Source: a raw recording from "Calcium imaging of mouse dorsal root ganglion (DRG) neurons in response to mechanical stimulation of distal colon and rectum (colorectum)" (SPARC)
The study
The authors remove mouse colorectum with its spinal nerves and dorsal root ganglia (DRGs) still attached, keep them in 32–34°C Krebs solution, and image whole ganglia while stimulating the colorectum mechanically, then chemically. The aim is to characterise the chemosensitivity of colorectal sensory neurons and map where they lie.

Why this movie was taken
It is one of many recordings made to find responding neurons. It shows the L5 DRG of mouse 20200414 (female, 17.5 weeks, zymosan group; the record does not explain the group). VGLUT2 neurons express the calcium sensor GCaMP6f (brighter when calcium rises). From the file name, the stimulus is probably graded colorectal distension, 15 to 60 mmHg; onset times are not recorded. Only a small share of a ganglion's neurons serve the colon. Top: widefield fluorescence, reduced in size. Bottom: the same field, aligned, showing each spot's rise over baseline relative to its surroundings (black none, white 4%), lightly smoothed. It hides field-wide changes; focus shifts, movement, debris or dust can light it up. 175 frames, about 0 to 35 s (timing inferred from this mouse's other recordings); one frame in 12 kept, so brief events can be missed. Scale unknown.

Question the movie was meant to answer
Do any neurons in this ganglion change calcium during the recording, and if so where and when?

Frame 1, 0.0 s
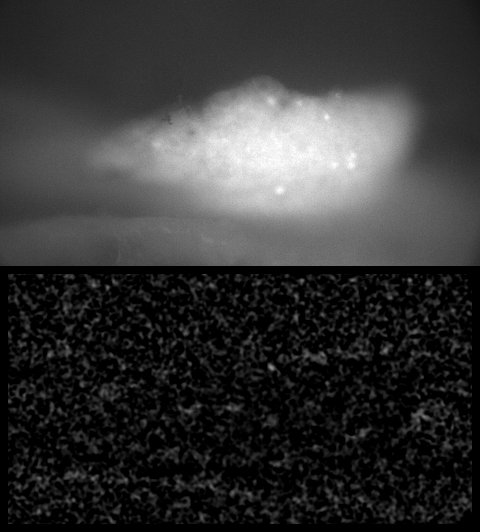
The L5 dorsal root ganglion holds the cell bodies of sensory neurons, each sending one axon branch to the periphery and another to the spinal cord. Most L5 neurons serve the hindlimb and other somatic tissue. In an optical survey of mouse L5–S1 ganglia, 90.8% of responding colorectal afferents lay in L6 and only 0.9% in L5, all of them high-threshold (PMC6513768), so very few responders, or none, should be expected here. When the colorectum is distended, stretch opens mechanosensitive channels in afferent endings, and spikes travel along the attached nerve. Those that invade the soma open voltage-gated calcium channels, and GCaMP6f brightens within a fraction of a second, then fades more slowly as calcium is cleared. Graded distension should separate low-threshold from high-threshold afferents.

At the start the ganglion looks quiet. Its packed VGLUT2 neurons blur into a shared glow, with a handful of somata standing out. Those cells may hold more sensor, have higher resting calcium, lie closer to focus or be damaged; brightness alone does not mean firing. The rise map is nearly all noise, equally grainy outside the tissue. One faint spot coincides with a bright soma near the ganglion's upper margin; it could be slight activity, but a small shift of a bright cell would look the same.

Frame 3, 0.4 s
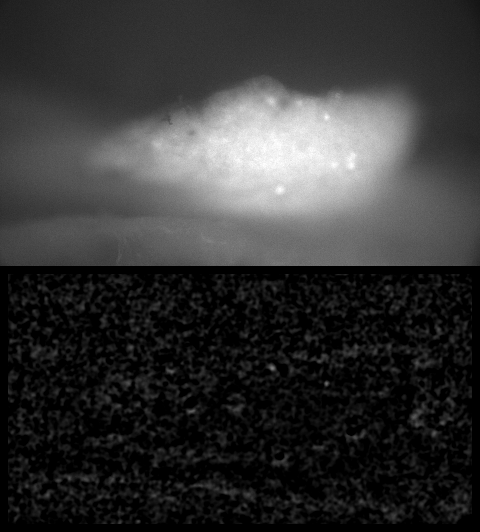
No neuron in the L5 ganglion shows a convincing calcium transient over this 0.4 s, so the afferents are either unstimulated or firing too little to load their somata with calcium.

The soma near the upper margin keeps its faint signal throughout, so that signal is not random noise. It neither climbs nor fades clearly, though, as a spike-driven rise would be expected to do. A second bright soma, nearer the ganglion's blunt end, now carries a similarly small spot. Both could reflect slight calcium elevation, but the ganglion's resting position probably differs slightly from the one behind the baseline; the tissue itself is still. Two of the brightest somata, one near the lower margin and one in the cluster toward the blunt end, have dark centres with thin bright lower rims, whereas calcium entry should brighten the whole cell body. A dark, non-fluorescent patch in the tapered part has a similar rim, which favours such an offset over activity and makes the two faint spots weak candidates.

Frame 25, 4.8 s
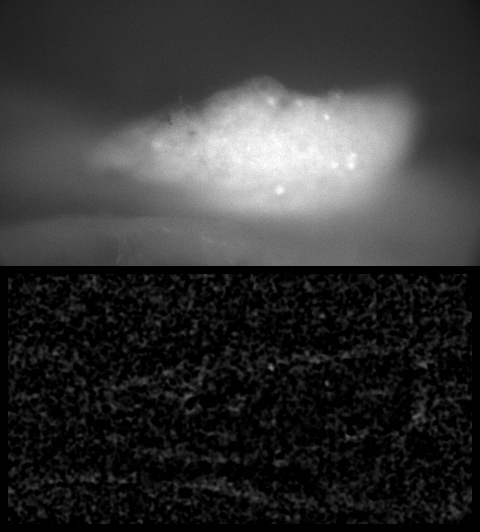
No L5 neuron shows a convincing calcium rise over these four seconds, so either distension has not begun or it is not driving cells in view hard enough to load their somata with calcium. The soma near the upper margin and the one toward the blunt end keep their faint signals without building or decaying. That steadiness fits a small offset from baseline better than spike-driven calcium entry.

The one brief change is a spot at the upper edge of the tapered part, brightest at 1.8 s, mostly gone by 2.2 s, weaker at 4.0 s and gone again by 4.8 s. GCaMP6f could rise and fall that fast with a short burst of spikes, but no distinct soma is visible there. The spot lies close to dark debris at the margin, and the tissue there also darkens below its starting level between flashes, which calcium entry would not do. Moving debris is therefore the likelier source. The ganglion as a whole stays still, so the flicker is local.

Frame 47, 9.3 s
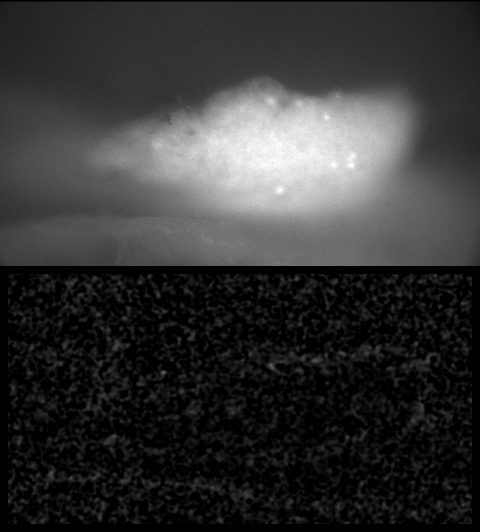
The L5 ganglion makes a small, sharp step at 5.6–5.8 s and then holds its new position, while its neurons stay quiet: no soma brightens and then decays as it would after a burst of spikes. The tissue moves toward its upper side by about a fifth of the imaged width of a bright soma. The first distension step pulling through the attached nerve could do this, although no pressure record confirms it. If so, it has not loaded any visible cell body with detectable calcium.

The two weak candidates lose ground with the step. The soma near the upper margin drops by about a third between 5.4 and 6.0 s and then drifts lower but stays visible, while the one toward the blunt end also dims. The dark centres and rims of the brightest somata, and the rim of the dark patch, largely fade too. A shared, abrupt change in cells and a non-fluorescent patch fits a change of position, rather than several neurons clearing calcium together.

The spot by the debris at the tapered part's upper edge keeps flickering, with no soma beneath it, so moving debris remains likelier than a firing neuron.

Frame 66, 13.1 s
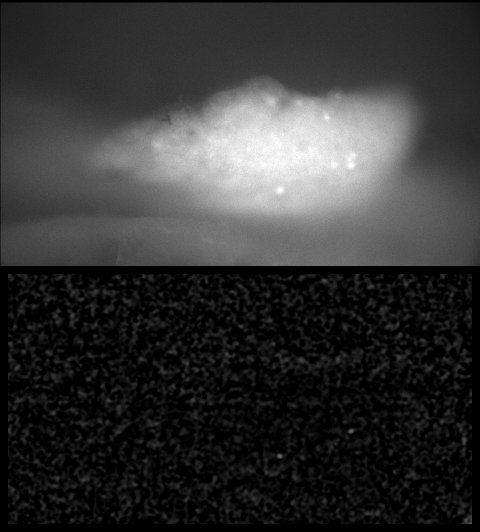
The L5 ganglion steps back at 10.3–10.5 s, after a hold of nearly five seconds, and makes a larger step at about 12.1 s; its neurons give no convincing calcium response to either. Streaks flash around the non-fluorescent patch in the tapered part at the first return. A softer glow beside that patch is present while the ganglion is at rest and gone once it steps again, so it follows position rather than firing.

A diffuse glow near the blunt end builds from about 9.3 s, peaks near 10.3 s and fades over the next two seconds. It outlasts the step back, and a deep neuron firing briefly could do this, but it is weak and matches no distinct soma, so it is only a weak candidate.

By 12.5 s the upper-margin soma loses its signal, while pinpoint signals appear in the bright soma near the lower margin and in one of the blunt-end cluster. The lower-margin soma gains about a tenth in peak brightness but narrows, so its total light does not change. Calcium entry should raise the total; the lower side of the ganglion has instead come into sharper focus as the upper side leaves it.

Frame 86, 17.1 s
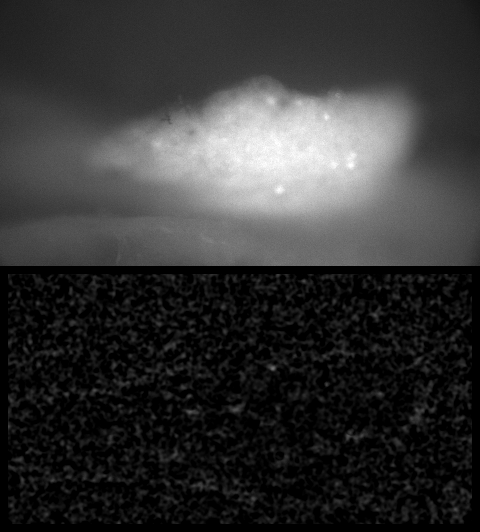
The L5 ganglion holds its second shifted position until 16.7 s and then steps back within about 0.2 s, with no convincing calcium response. The bright soma near the lower margin and its counterpart in the blunt-end cluster keep their pinpoint signals from 13.1 to 16.5 s without steady growth. By 17.1 s both are largely lost, while the upper-margin soma lights up again and looks crisper. The lower-margin soma instead looks broader, with a dark centre in the rise map, as it did early on.

This exchange between opposite sides of the ganglion argues against calcium entry in those two cells. Two neurons would have to clear calcium together just as a third loaded; a focal shift of the ganglion, bringing one side into focus as the other leaves it, is simpler. Both holds so far last nearly five seconds and the second moves the tissue further. That resembles graded distension given in 5-second pressure steps, as in earlier work with this kind of preparation (PMC6513768), so the colorectum is probably tugging the ganglion through its nerve.

The weak spot in the tapered part at 15.1–15.7 s lies on the non-fluorescent patch. The diffuse glows at 17.1 s, below that patch and mid-ganglion, are probably the rims of dust shadows on the optics.

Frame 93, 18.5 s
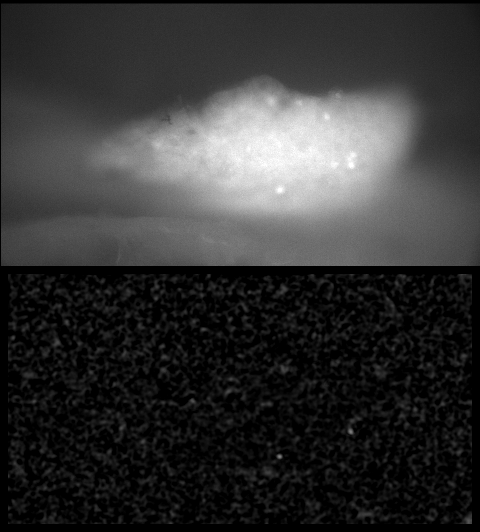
The L5 ganglion makes its third and so far largest step at 18.5 s, and its neurons still show no convincing response to it. The upper-margin soma holds its weak signal until 18.3 s, then falls almost to noise at 18.5 s. In the same 0.2 s step, pinpoint signals return in the lower-margin soma and one cell of the blunt-end cluster. The lower-margin cell again looks compact and crisp, while the upper-margin one softens.

GCaMP6f could brighten that fast in a firing cell, but two neurons would have to load just as a third went dark, repeating the exchange seen at the second step. Refocusing as the tissue is pulled explains this better, and the pull probably comes from the colorectum through the attached nerve.

The diffuse glows below the patch and mid-ganglion vanish with the step, as rims of dust shadows would. One other mid-ganglion spot is different: it is compact, about the size of a soma, and appears at 17.9–18.1 s while the ganglion is still. A short burst of spikes could give such a brief GCaMP6f transient, but it is seen in only two frames and its peak is little above chance fluctuation, so it remains a weak candidate.

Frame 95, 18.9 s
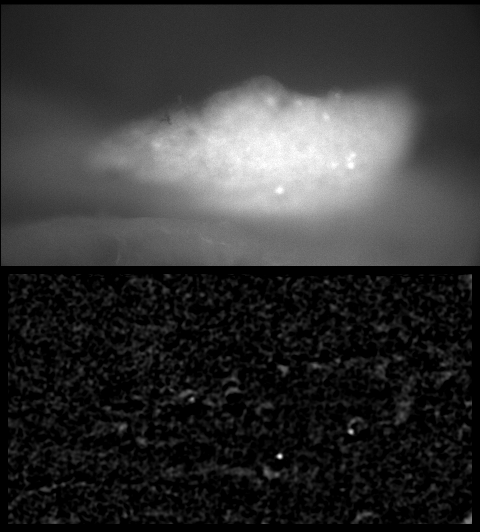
The L5 neurons still give no clear calcium response as the ganglion completes its step. The lower-margin soma's signal rises from 18.5 to 18.9 s, and one cell of the blunt-end cluster strengthens with it. Spikes arriving in two colonic afferents could do this, since GCaMP6f reports calcium entry within a few hundred milliseconds.

However, the ganglion is still creeping toward its new position over the same 0.4 s, and structures that cannot fire change with it. The blunt margin and the edge of the separate tissue below the ganglion light up faintly, while the upper-margin soma stays dark. The lower-margin soma gains about a quarter in peak brightness over its resting state but narrows, so its total light hardly changes. That is refocusing rather than calcium entry. The blunt-end soma changes less in width, so a small true rise there is harder to exclude.

Crescents of similar size appear around the non-fluorescent patch and in the upper shoulder, where no distinct soma stands out. They are probably dust shadows on the optics, across which the tissue has slid.

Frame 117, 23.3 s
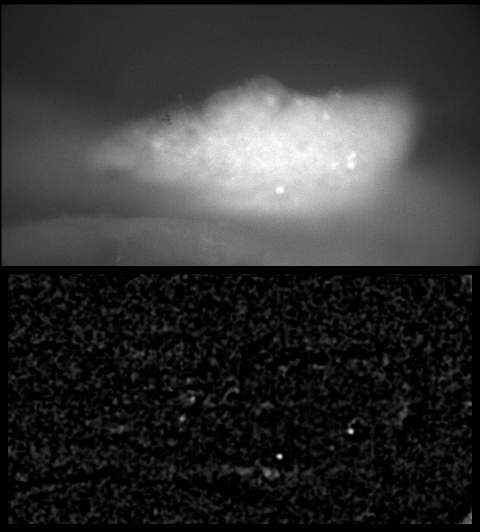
One L5 neuron probably begins to fire. A compact signal below the non-fluorescent patch in the tapered part is hardly evident at 20.3 s, rises over about half a second to 21.1 s, and stays near 2% above its surroundings to 23.3 s, dipping slightly at 21.9 s. The ganglion holds still through this rise, so movement does not explain it. The spot keeps one place and is about as wide as the neighbouring somata, which makes drifting debris unlikely. An afferent firing repeatedly could build calcium this way. No distinct soma stands out there, but a neuron with low resting calcium would sink into the ganglion's glow. It starts about two seconds into the hold, so if the hold is a distension step, the cell is recruited late.

The lower-margin soma and its blunt-end counterpart keep nearly constant signals for over four seconds, with no clear decay, and the lower margin beneath the first soma stays lit with them. Sustained firing could hold calcium at a plateau, but a ganglion held in a new focal position is likelier.

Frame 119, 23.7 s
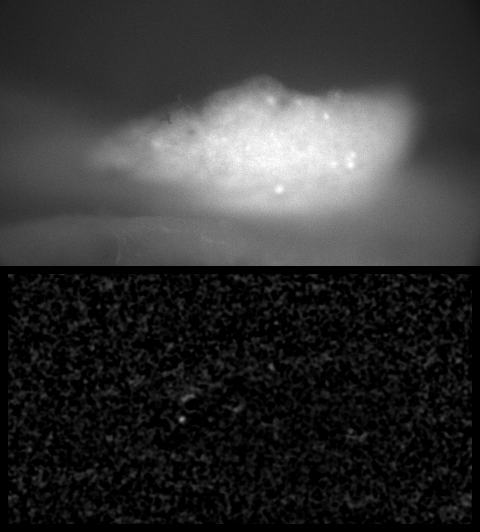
The L5 neurons now separate into two kinds of signal: the two strongest spots collapse, while the new candidate in the tapered part persists. The ganglion steps back at 23.5 s, after another hold of about five seconds. The lower-margin soma falls to about noise by 23.7 s and its blunt-end counterpart to a faint remainder, along with the glow at the lower margin. Ending a firing plateau could lower calcium in both cells, but it would not darken the tissue edge with them. The lower-margin soma also broadens again as it dims, so the ganglion has returned toward its earlier focal position. This argues strongly against sustained firing in those two cells.

The compact signal below the non-fluorescent patch survives that shift, which is about two-thirds of a soma's imaged width, at similar or slightly greater strength. A movement signal would have changed with it, so a calcium rise in a neuron is now the likelier reading. Calcium would be expected to outlast the stimulus while the cell clears it, or firing may simply be continuing. Whether the cell serves the colon is not shown.

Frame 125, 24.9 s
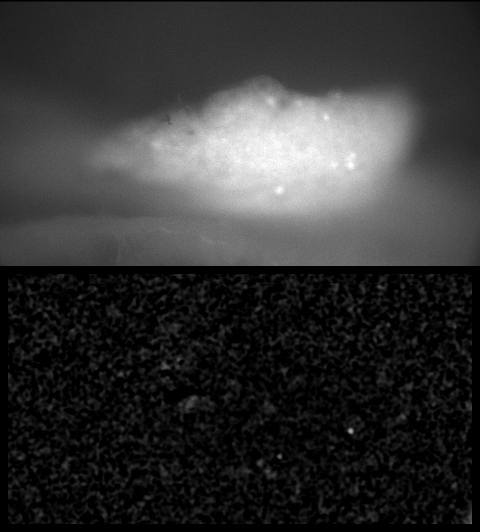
The L5 neuron below the non-fluorescent patch switches off: its compact signal holds at 23.9 s, weakens at 24.1 s and is nearly at noise by 24.3 s. The ganglion is still throughout this fall, so calcium clearance after firing stops is the best explanation; GCaMP6f decays within hundreds of milliseconds after brief activity, and a small soma could clear calcium that fast. In separate recordings of this ganglion, a compact signal rises and falls at the same place at other times, most clearly during mucosal shear flow in the same focal plane, when the tissue makes no comparable steps. Debris would not be expected to return to one spot, so this is probably a neuron. Its signal ends within a second of the ganglion's return, which fits a response to distension, but spontaneous firing remains possible.

At 24.9 s the ganglion begins to move again, and pinpoint signals return in one blunt-end soma and, more weakly, in the lower-margin soma. The dark patch lights up in the same step, as does the debris at the upper edge. Neither can fire, so the start of another step explains this better than renewed spiking.

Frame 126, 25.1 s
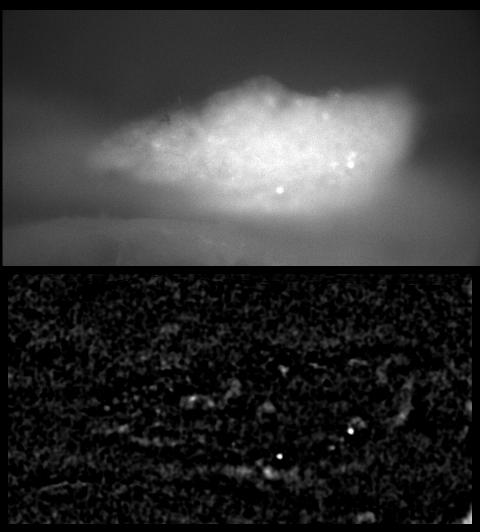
The L5 ganglion makes its broadest shift so far, the fourth of a growing series, and its neurons give no separable calcium response. Within 0.2 s it moves by about one and a half times the imaged width of a bright soma. The lower-margin soma and its blunt-end counterpart go from weak signals to the strongest in the field, and both look compact and crisp. Meanwhile the upper-margin somata dim and broaden, and the non-fluorescent patch blurs. The apparent rises at the patch and in the upper shoulder probably combine this defocus with the tissue sliding past dust shadows on the optics.

The blunt margin, the lower margin and the edge of the separate tissue below light up in the same step. No pattern of spiking would brighten these edges, so the ganglion has tilted or moved in depth, bringing its lower side into focus. If distension is pulling on the attached nerve, real afferent firing could coincide with this movement and be masked. Only a signal that outlasts the shift, or decays independently of it, would reveal that.

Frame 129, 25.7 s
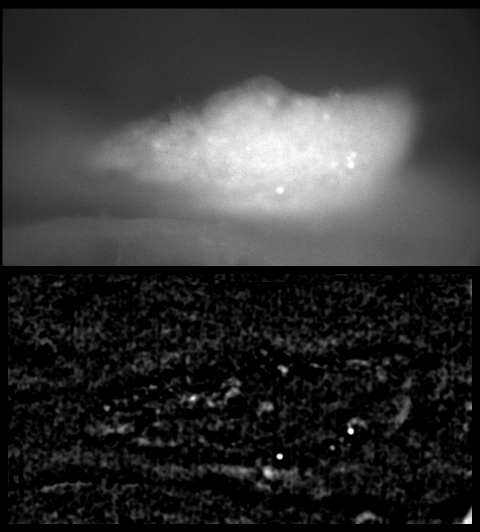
The L5 neurons show no new calcium transient. The ganglion recoils by about a third at 25.3 s and then creeps outward again, as tissue under a sudden, maintained pull might do. The lower-margin soma and its blunt-end counterpart hold their strong signals from 25.1 to 25.7 s without clear growth or decay. The lower margin and the edge of the separate tissue stay lit with them. Because tissue edges cannot fire, this shared plateau fits a held displacement better than sustained spiking, though it cannot exclude firing hidden beneath it.

By 25.7 s the upper-margin somata look slightly crisper than during the jolt but stay dimmer and broader than at rest, while the lower-margin soma stays narrow. Motion therefore added little to the blur, and a shift of focus between the two sides remains the main explanation. A dimmer soma beside the blunt-end cluster and a small spot near the tapered tip also carry faint signals. Both glowed in the previous hold and vanished with it, so they too probably follow position rather than firing.

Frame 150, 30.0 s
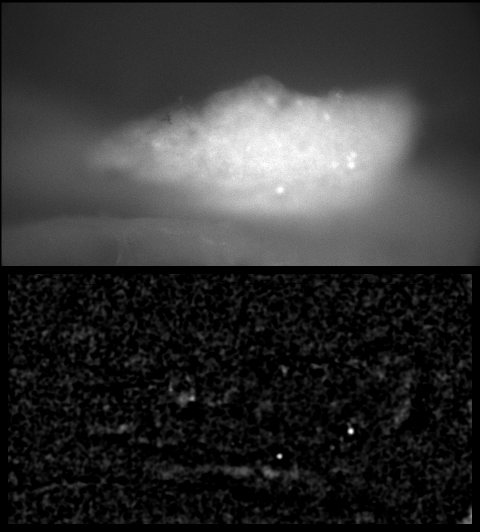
The L5 neurons show no calcium transient that can be separated from movement. The ganglion creeps a little further outward over about four seconds, then returns most of the way by 30.0 s. From 25.7 to 29.4 s the lower-margin soma and its blunt-end counterpart stay near a plateau, as do the lower margin and the signals around the non-fluorescent patch. Afferents firing at a steady rate could hold calcium level, but tissue edges and a patch without sensor could not share that plateau. The neuron below the patch gives no signal that stands clear of its surroundings, although movement this large could hide a weak one.

At 30.0 s most of these signals weaken together. The spot near the tapered tip and the faint one beside the blunt-end cluster fall steeply, which makes both poorer candidates. The lower-margin soma dims but stays visible, while the blunt-end soma remains strong. Their unequal loss could mean calcium is still raised in the blunt-end cell, but different depths in a returning ganglion would probably do the same.

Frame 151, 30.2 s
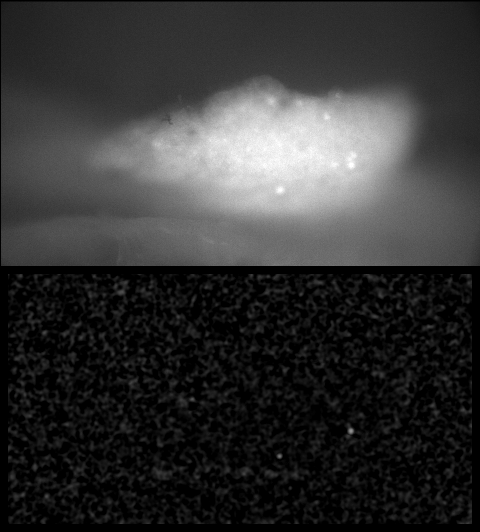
The L5 neurons still give no separable calcium response; the ganglion continues back toward its earlier position. Within 0.2 s the blunt-end soma and the lower-margin soma both lose about half of their signal, though neither disappears. The lower margin falls by about half and the area around the non-fluorescent patch by over a third in the same step. The lower-margin soma looks slightly broader, while the debris at the upper edge looks crisper, as expected if focus is moving away from the ganglion's lower side.

If firing had stopped, calcium would fall in the two somata, but it would not darken tissue edges by a similar fraction. The blunt-end soma's strong signal at 30.0 s now looks less like lingering calcium, since it drops with everything else. The small remainder in both cells probably reflects an incomplete return, although slight residual calcium cannot be excluded.

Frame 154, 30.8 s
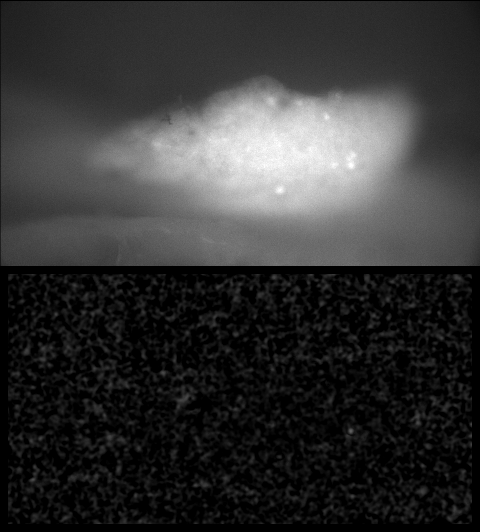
The L5 neurons show no new calcium rise as most of the shift-linked signals drain away. The lower-margin soma is at about noise by 30.4 s, with only a hint of a dark-centred ring by 30.8 s. Its blunt-end counterpart drops again by 30.4 s and then levels off as a faint spot to 30.8 s.

Residual calcium in the blunt-end cell remains possible, but a level remainder is not the smooth decay that clearance would give. The ganglion has also stopped short of its starting position and is only easing back. Both cells' signals have followed displacement throughout, so an incomplete return to the original focus is more likely.

A faint smear strengthens on the non-fluorescent patch in the tapered part by 30.8 s. Because that patch carries no sensor and has lit up with earlier movements, the smear probably marks small local motion rather than a firing afferent.

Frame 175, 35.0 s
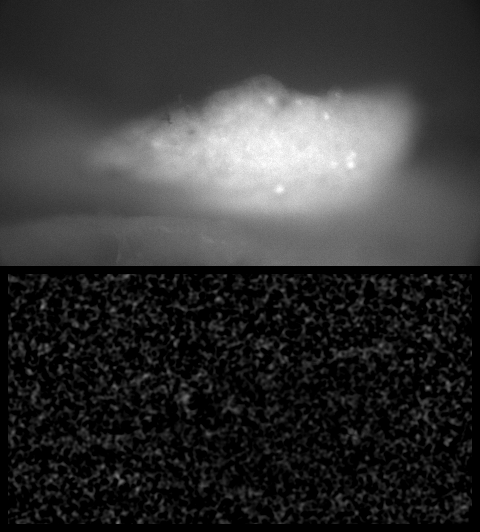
The L5 neurons end the recording without a clear new response. The blunt-end soma's remnant wavers just above noise to the end and never fully clears. Slow calcium clearance from a large cell body could leave such a tail, but the ganglion also rests slightly displaced from where it began, so a small focal offset is likelier.

The smear on the non-fluorescent patch peaks at about 31.2 s and then flickers without settling, although the ganglion hardly moves; local debris or an optical shadow probably causes it. The last frame is grainier even outside the tissue, which is noise rather than activity.

Over the whole recording, the ganglion is displaced four times, each hold lasting about five seconds and each larger than the last, which fits a graded distension series. Almost every bright spot follows those displacements. One does not: the compact signal below the patch at 21–24 s, which is probably a firing neuron, though its link to the colon is unproven. So few responders fit an L5 ganglion (PMC6513768), but movement and skipped frames mean weak or brief responses cannot be excluded.

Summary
L5 sensory neurons send axons to the periphery and spinal cord, mostly serving somatic tissue. Distension should open stretch-sensitive channels in any colonic endings. Spikes reaching the soma would admit calcium and brighten GCaMP6f.

The ganglion is displaced and returned four times: about 5.8–10.3, 12.1–16.7, 18.5–23.3 and 25.1–29.8 s. Each hold is larger than the last, in a ratio of roughly 1 : 1.6 : 3.3 : 7. Earlier work with this kind of preparation used four 5-second pressure steps, 15 to 60 mmHg (PMC6513768). A second distension recording of this ganglion, at another focal plane, shows nearly the same timetable; a mucosal-shear recording does not. The holds are therefore very probably the distension steps.

From the second hold on, the lower-margin soma and one blunt-end soma visibly brighten and then fall as the ganglion returns. The lower-margin soma narrows as its peak rises, so its total light stays constant, while upper-margin somata broaden and dim. In the second recording the same step makes the lower-margin soma dimmer and broader. This is refocusing, not calcium. One compact spot below the dark patch (about 20.7–24.1 s) does not follow the movement and is probably a neuron.

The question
The movie answers mostly yes, for one probable cell. The spot below the patch rises about two seconds into the third hold, stays near 2% above its surroundings, survives the return at 23.5 s and falls at 24.1–24.3 s while the ganglion is still. A transient also occurs at that place in two other recordings of this ganglion, most clearly during shear flow, so debris is unlikely. It is smaller and slower than the 3% rise within 200 ms one survey required (PMC6513768). It does not stand clear of movement in the larger fourth hold, and it could be spontaneous, so a colonic response is unproven. The lower-margin soma is not a responder. The blunt-end soma narrows less and its total light rises slightly, so a small response there cannot be excluded. A mid-ganglion spot (17.9–18.1 s) and a diffuse glow near the blunt end (peak about 10.3 s) are weak candidates. Skipped frames and masking could hide others.

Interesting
1. Distension seems to drag the ganglion through its nerve, and might even stretch axons directly. The pattern is clear and the timing strongly suggestive, but no pressure trace confirms it. Synchronise a pressure trace, then repeat with the nerve pinned near the ganglion.

2. A few somata stay far brighter than their neighbours throughout, and these give the strongest false signals. They could hold more sensor, have raised resting calcium, be damaged or simply lie shallower. I am sure of the brightness, not the reason. Test with a calcium-insensitive co-expressed fluorophore, a dead-cell dye and optical sectioning.

3. The neuron below the patch is recruited late in a middle step and is also active in the shear recording. All seven L5 afferents in one survey were high-threshold muscular, unresponsive to shear (PMC6513768), so it may be a mixed afferent or fire spontaneously. I have moderate confidence in the neuron and low confidence in its class. Test with repeated distensions, all frames, a no-stimulus recording, retrograde colonic tracing and block of nerve conduction.

